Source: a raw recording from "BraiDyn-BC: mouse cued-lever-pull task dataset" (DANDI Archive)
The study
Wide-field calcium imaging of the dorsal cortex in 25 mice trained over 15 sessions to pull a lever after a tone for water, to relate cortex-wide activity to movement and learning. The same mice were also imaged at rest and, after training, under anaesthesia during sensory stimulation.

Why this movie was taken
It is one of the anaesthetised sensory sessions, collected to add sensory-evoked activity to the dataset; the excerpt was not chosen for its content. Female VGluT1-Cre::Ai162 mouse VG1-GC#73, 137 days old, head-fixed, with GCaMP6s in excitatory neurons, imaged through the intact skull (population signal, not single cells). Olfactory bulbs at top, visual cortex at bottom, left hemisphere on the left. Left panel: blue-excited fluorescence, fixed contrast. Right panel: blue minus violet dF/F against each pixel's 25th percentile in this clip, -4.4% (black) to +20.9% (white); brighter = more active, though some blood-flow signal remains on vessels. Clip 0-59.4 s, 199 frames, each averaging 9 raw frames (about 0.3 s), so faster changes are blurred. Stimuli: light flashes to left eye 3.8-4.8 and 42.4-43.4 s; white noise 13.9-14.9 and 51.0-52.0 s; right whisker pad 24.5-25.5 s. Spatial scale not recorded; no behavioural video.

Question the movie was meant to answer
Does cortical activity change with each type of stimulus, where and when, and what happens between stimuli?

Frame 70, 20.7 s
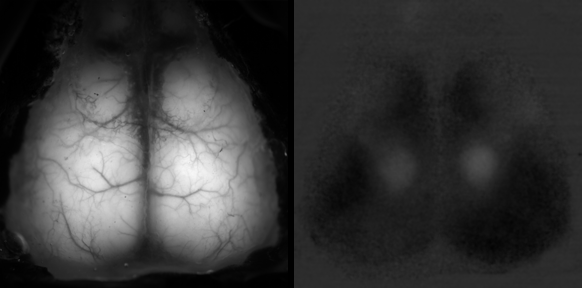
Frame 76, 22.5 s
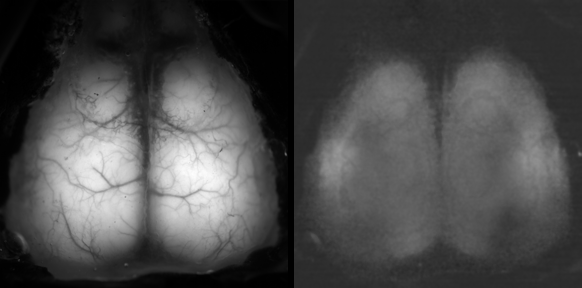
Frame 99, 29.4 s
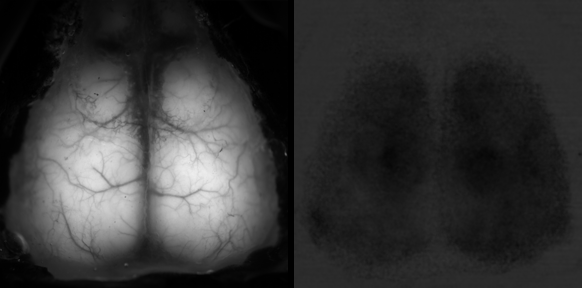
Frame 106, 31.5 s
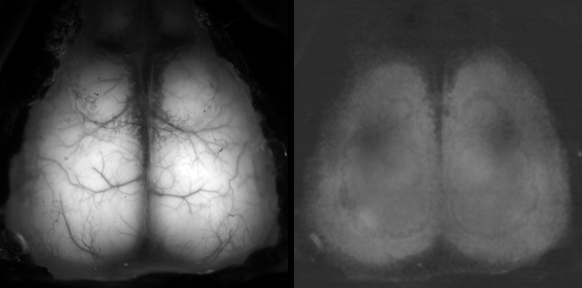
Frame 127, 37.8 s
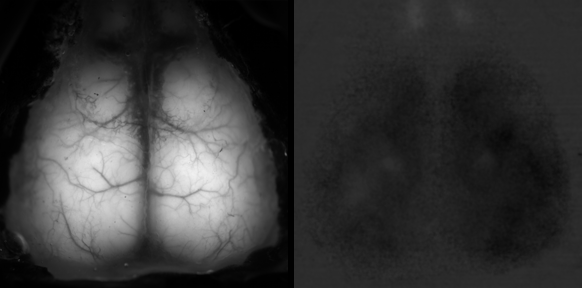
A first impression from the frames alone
A bilateral somatosensory module runs out of step with the cortex-wide cycle: late to fire, late to join. Frames: two compact mirror-image patches brighten or persist while the surround darkens (20.1-20.7, 35.4-37.2, 41.4-42.3, 47.1-47.4 s). The same central territory forms dark holes when waves arrive (39.0, 44.1, 49.2 s) and is darkest early in one silence (28.8-29.4 s). Known: slow waves under anaesthesia can be local, and callosal axons help synchronise the hemispheres. Inference: this may be one module delayed against the cortex-wide cycle, with its own thalamic drive, slower recovery or feedback from unseen limb twitches, rather than random local escapes. The left/right balance varies, so coupling between the pair is not fixed.

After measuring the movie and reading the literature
Mirror-image cortical patches briefly leave the sleep-like wave
In one minute from one anaesthetised mouse, two matching round patches of the left and right cortex sometimes (in about a third of the wave's switches) stay active or silent when the cortex around them has changed, but they are not reliably late, and other matched pairs do much the same.

The decisive test, the full session at 30 Hz in several anaesthetised mice, could not be run. What follows rests on one minute from one mouse.

The picture is real. As the cortex alternates between active and silent states, two compact mirror-image patches in its central part sometimes stay bright while the surround darkens, or stay dark while it brightens. At 20.4 s they stand 2.5 and 3.9 points of dF/F above a surrounding ring; at 39.0 s they lie 1.7 and 1.9 below. Blue fluorescence alone shows this and implied violet does not, so neither the subtraction nor blood flow made it. Averaging nine raw frames blurs timing but would not make paired patches.

It is occasional rather than regular. Both patches lingered above their ring in 3 of 12 falls, and were below in 2; at 13 rises both were below in 4 and never above. Nor is the pair unusual: its count of islands and holes is at the 86th percentile of mirrored positions, a shifted trace gives as many 8% of the time, and its left-right coupling is typical.

The proposed consistent delay is weak. The late fall rests on the cycles chosen for the report; without them 3 of 6 and 3 of 7 falls are late. The four dark cycles at rises agree with lateness to join, but they are few, one follows the eye flash, and median rise timing is ordinary. A regression lag of tens of milliseconds is positive in all 12 patch measurements of six movies. Against it, it reaches the top percent in only three movies, the left patch loses it when cited cycles are removed, and it follows local signal size in five of six movies. Indicator kinetics or wave geometry could make it.

The territory is not peculiar to anaesthesia: a seed in either patch recovers its partner in all six movies, five of them awake. Its link to body movement is strong in one awake movie, modest in three and absent in this mouse awake. Hindlimb or trunk somatosensory cortex is therefore an inference from position.

The retrieved passages of the source paper use these sessions for averaged sensory maps only. Mirrored, regionally organised slow waves, with hindlimb-seed maps, are reviewed in PMC5174115, and local asynchrony under anaesthesia in rats is reported in PMC7835516. Only the single-cycle examples remain. Thalamic, callosal or twitch causes are untested.

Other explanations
1. A truly delayed module. For: regression on the ring gives +0.043 s L, +0.070 s R, 99.5th percentile of mirrored pairs; positive in 12 of 12 patch measurements over 6 movies, blue included. Against: the pair reaches the 99th percentile in only 3 of 6 movies (others 0.94, 0.91, 0.80); without the cited windows L is 0.022 +/- 0.016 s, not distinguishable from zero, R 0.053 +/- 0.019 s; it is far below the 0.3 s frame; it tracks local signal size across the map in 5 of 6 movies (r 0.42-0.76; -0.37 in one), and rise and fall slopes do not agree between movies. About 15% as a neural delay.
2. Ordinary local variability of any mirrored pair. For: event count 86th percentile, shift test 8%, mirror correlation 51st percentile. Against: compact, repeated place and shape. This overlaps the best explanation and may be all there is.
3. Blood flow or subtraction artefact. Against: blue alone shows it, implied violet does not. Under 5%.
4. Unseen limb twitches. Holes not explained; no video or EMG. About 10%, untested.
5. Stimulus. The 44.1 s hole lies in the wave following the left-eye flash. No listed stimulus in the 3 s before 20.4 or 47.1 s.

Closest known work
Nearest opened: PMC5174115 (passages), review of voltage-dye imaging in anaesthetised mice. Same: mirrored slow waves coordinated through the callosum, regional distribution following functional circuits, hindlimb-seed maps of spontaneous activity. Differs: correlations over minutes, not single-cycle islands and holes. Left as new: only these single-cycle examples in one mouse under this anaesthetic.
PMC7835516 (passages): rats, isoflurane burst suppression; local asynchrony with strong homotopic correlation. Differs: species, anaesthetic, no fixed limb pair.
PMC5401891 (passages): global wave motifs, cites locally restricted slow waves. Differs: events under half of cortex excluded.
PMC5328594 (passages): spontaneous motifs and hindlimb-seed maps. Differs: no escape or lag.
PMC6814845 (passages): hindlimb maps, zero-lag connectivity. Differs: no timing.
The originals by Mohajerani and colleagues (PMC6632233, PMC3928052) were not available.

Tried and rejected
Cross-correlation with the cortical mean: +0.04 and +0.05 s, 74th and 80th percentile. Fall lag at the 0.5 level: 0.00 and -0.02 s. Two crossings at 13.7 s and one at 56.7 s had no sensible match and were dropped. Not possible here: 30 Hz full session, a phase-shuffled test, other anaesthetised mice, touch mapping, EMG or video.
Data handling: each frame averages 9 raw frames (0.3 s), so sub-frame lags are estimates; the clip is one minute and was not chosen for content; subtraction and percentile baseline do not create the patches, since blue raw intensity shows them, but a projected population signal through skull cannot separate cells or layers.

